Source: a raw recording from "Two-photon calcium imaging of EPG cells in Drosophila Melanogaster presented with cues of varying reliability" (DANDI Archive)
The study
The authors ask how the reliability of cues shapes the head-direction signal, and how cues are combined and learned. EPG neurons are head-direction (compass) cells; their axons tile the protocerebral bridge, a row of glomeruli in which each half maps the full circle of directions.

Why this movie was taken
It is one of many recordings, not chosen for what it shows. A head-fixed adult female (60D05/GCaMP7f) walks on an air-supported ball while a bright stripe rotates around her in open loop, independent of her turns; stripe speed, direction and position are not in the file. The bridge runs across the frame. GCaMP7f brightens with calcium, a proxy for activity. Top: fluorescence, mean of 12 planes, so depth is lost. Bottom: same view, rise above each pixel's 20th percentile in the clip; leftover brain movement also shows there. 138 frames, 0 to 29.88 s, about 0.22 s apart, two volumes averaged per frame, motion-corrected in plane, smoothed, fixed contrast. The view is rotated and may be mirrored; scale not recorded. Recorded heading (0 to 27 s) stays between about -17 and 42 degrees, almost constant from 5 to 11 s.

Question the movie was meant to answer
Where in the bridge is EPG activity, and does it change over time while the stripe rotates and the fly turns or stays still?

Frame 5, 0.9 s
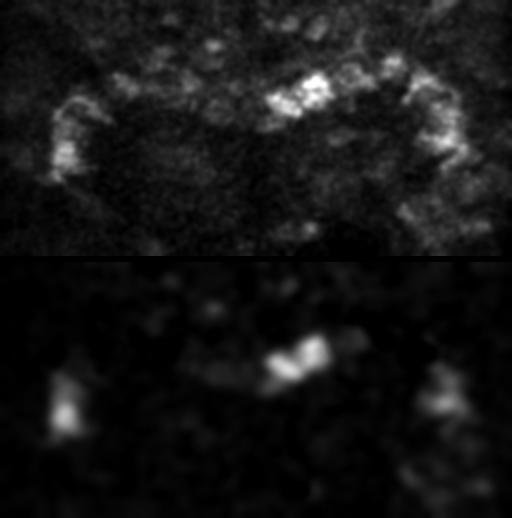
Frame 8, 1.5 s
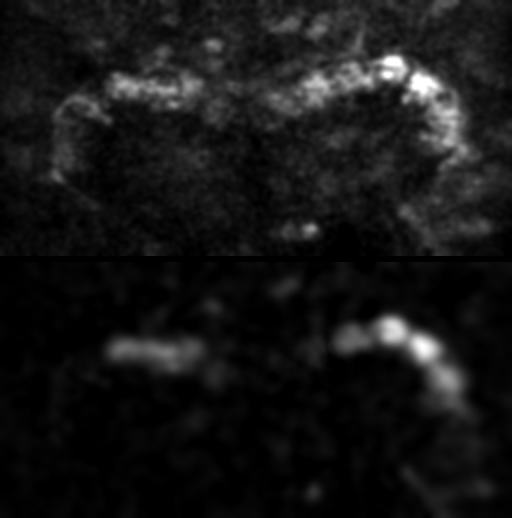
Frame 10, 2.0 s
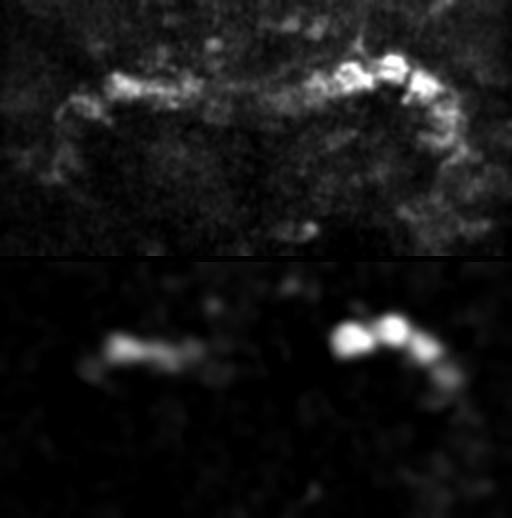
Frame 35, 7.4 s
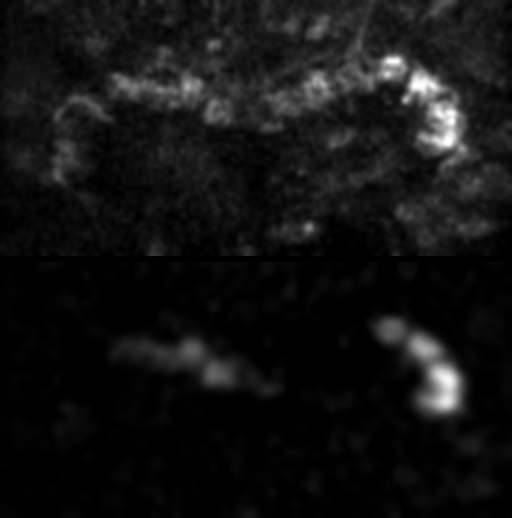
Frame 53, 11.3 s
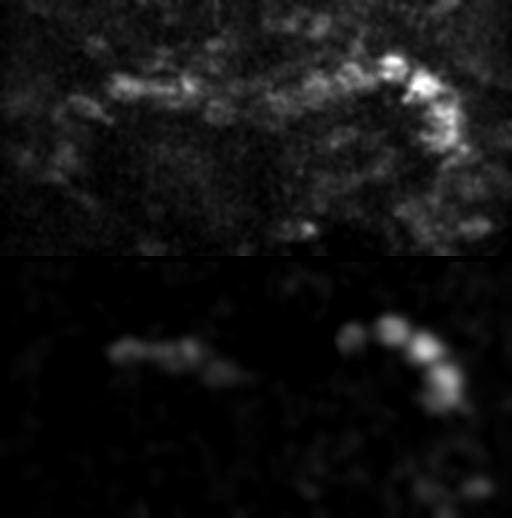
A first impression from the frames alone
Two separated activity sites coexist in both halves during the weak, constant-heading period. Seen: at 5.9 s the third glomerulus and the lateral end are both bright and the fifth between them is clearly dimmer; the other half also shows two patches (mid-arc and medial). The gap recurs at 7.6 s and, by the notes, at 9.8 s. A similar split returns at 27.3 s, when activity is again weak, but not at 13.5-15.3 or 18.8-22.9 s. Known: ring attractor models with broad inhibition normally allow one bump, and the innermost and lateral ends are ring neighbours, so co-activity of those two ends alone would be one bump at the seam. The third-to-lateral split is not explained that way. Inference: when gain is low, a stimulus-evoked site can ignite without extinguishing an older one, perhaps one set by the fly's steady heading. Calcium decay and volume averaging could make a jump look like two sites, but a lagging site that holds or recovers argues against decay alone.

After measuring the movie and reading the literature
One compass spot stays lit beside a moving one
In one recording of one fly, while a stripe circled it about every two seconds, one spot in the compass cells kept roughly half of its brightness through four whole stripe turns as another spot kept sweeping past; whether the two are ever truly active at the same instant could not be tested.

What is missing comes first. Single volumes, stripe position and ball speed were unavailable, no second recording at this stripe speed was opened, and no one-bump simulation with jumps was run. Whether two compass sites are active at the same instant, and why, is untested.

The fly compass is usually described as one bump on a ring, shown twice along the protocerebral bridge. Here the stripe circled every 1.94 s, the fastest of five movies. The reader saw two patches in each half. They are there at 5.9 and 9.6 s and after 25 s: 8 of 138 frames pass a strict test in both halves, against 1.7 expected, or 7 without one in the start transient. Raw splits alone prove little, because simulated single bumps often pass a simpler test.

The firmer result is underneath. In 4 of 4 stripe cycles from about 5 to 13 s, lateral site R8 and its ring partner L1 in the opposite half kept 0.37-0.60 of peak, while R2 emptied. Their slow changes match (r 0.96), which argues against motion or focus. When the moving bump reached R4, R8 dipped and rose again in 5 of 6 passes, by more than 40 units in 4; L1 rose clearly in only 1. With a 0.35 s decay, R8 and L1 still need drive of 0.59 and 0.47 while the moving bump is at R2-R3. That phase is only 90-135 degrees away, and the L1 result fades if decay is 1 s. R7's partner L2 shows no such drive.

Several results go against coexistence. Decay correction turns three first split frames mainly into the new site alone, and frame 46 into the old one, as alternation would. The strict test after 0.35 s correction found no frame in both halves. Two-bump fits were as frequent in strong activity (27%) as in weak (19%), so low gain is not required.

The processing could contribute. Averaging two volumes merges about 40 degrees of stripe travel, so a fast alternation can look like coexistence. Averaging 12 planes merges depth, and the clip is only 30 s. None of these readily gives a matching partner signal across the bridge.

Heading is not shown to set the site: here it moved half the ring for about 50 degrees of heading. Constant-heading epochs in three other movies lacked it, 0 of 3, but with slower stripes. A missing arena panel is another untested cause.

Brief splits occur in 4 of 4 other movies, mostly at jumps. The source fits one bump per time point; its Extended Data Fig. 7 could not be seen. The nearest paper opened models switching between two bars. What remains new is a half-active standing site under one fast cue, in one movie of one fly.

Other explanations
1. Indicator decay after a jump. Explains much of each first split frame. Against it as sole cause: R8 stays at 0.45-0.60 of peak in 4 of 4 cycles while R2 empties, and R8 re-rises in 5 of 6 passes. At tau 1 s or more L1 no longer demands extra drive, but R4-R6 would then need strongly negative drive. 0.15.
2. One bump alternating between two places, blurred by the indicator and by two-volume averaging. Frames 44-47 run R7/R8, R4, R7/R8, R3 after deconvolution. Not excluded; 0.45, at least as likely as simultaneity.
3. One broad bump across the seam R8-R1-R2-R3. Possible for the a check drive test, where the moving site is only 90-135 deg from R8. It does not fit the R4 against R7-R8 frames, where R5 and R1-R3 are dimmer.
4. Motion, focus or stripe light. Shifts at most 0.6 px, no consistent off-bridge change, partner match across the bridge. 0.05.
5. Stripe visibility. One top-row panel on the fly's right was missing; at about 180 deg/s the stripe would be half height for about 0.17 s, which could weaken drive at one phase. Untestable without stripe position.
6. Heading-set site. In this movie it moved about half the ring while heading changed about 50 deg, and returned with heading at 24-33 deg. Across movies slow phase against heading varies in sign and between halves. Absence in 0 of 3 constant-heading epochs is confounded by slower stripes, so it weighs little. Not supported, not excluded.
7. Stripe speed itself (the bump cannot follow 180 deg/s). Fits 1 fast movie with, 3 slow without; a single case, untested.

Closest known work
Nearest opened: PMC5328262 (passages), a model of the fly compass in which, with two bars, the bump transitions between tracking each, said to match Seelig and Jayaraman. Same: competition and switching between positions. Differs: two visual cues, transitions, a model. Left as new: under one fast cue, a site that stays partly active through 4 of 4 cycles in one movie.
PMC12321575 (source, passages): same recordings; one-bump fits; under cue conflict the bump follows the shifted cue or stays. No coexisting sites found.
PMC12724720 (passages): EPG activity rises with rotational speed, relevant to the weak signal in a still fly; no second bump in the passages read.
PMC9584540 (abstract only): theory of multi-bump ring attractors.
PMC9286743 (abstract only): learned fly path-integration model; two bumps not checked.
From memory, not checked: Kim et al. 2017, an optogenetically injected bump competing with the native one.

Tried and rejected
Low gain as a requirement: flagged raw frames have median amplitude percentile 0.37 here and 0.59, 0.33, 0.70, 0.21 in the others, and two-bump fits are as common in the strong period; yet strict raw splits are absent at 18.4-24 s, so in this movie alone the reader's contrast holds.
Strict two-peak test after decay correction, both halves, this movie: 0 frames at tau 0.35, 5 at tau 0.7 (1, 2, 28, 55, 114; 0.6 expected). The first is a result against coexistence, though differencing amplifies noise; it was not shown to detect a known two-site case.
Simple raw-split criterion: fires in 9-33% of simulated single-bump frames, so raw splits alone are not evidence.
A check failed on a library argument and was rerun as a check.

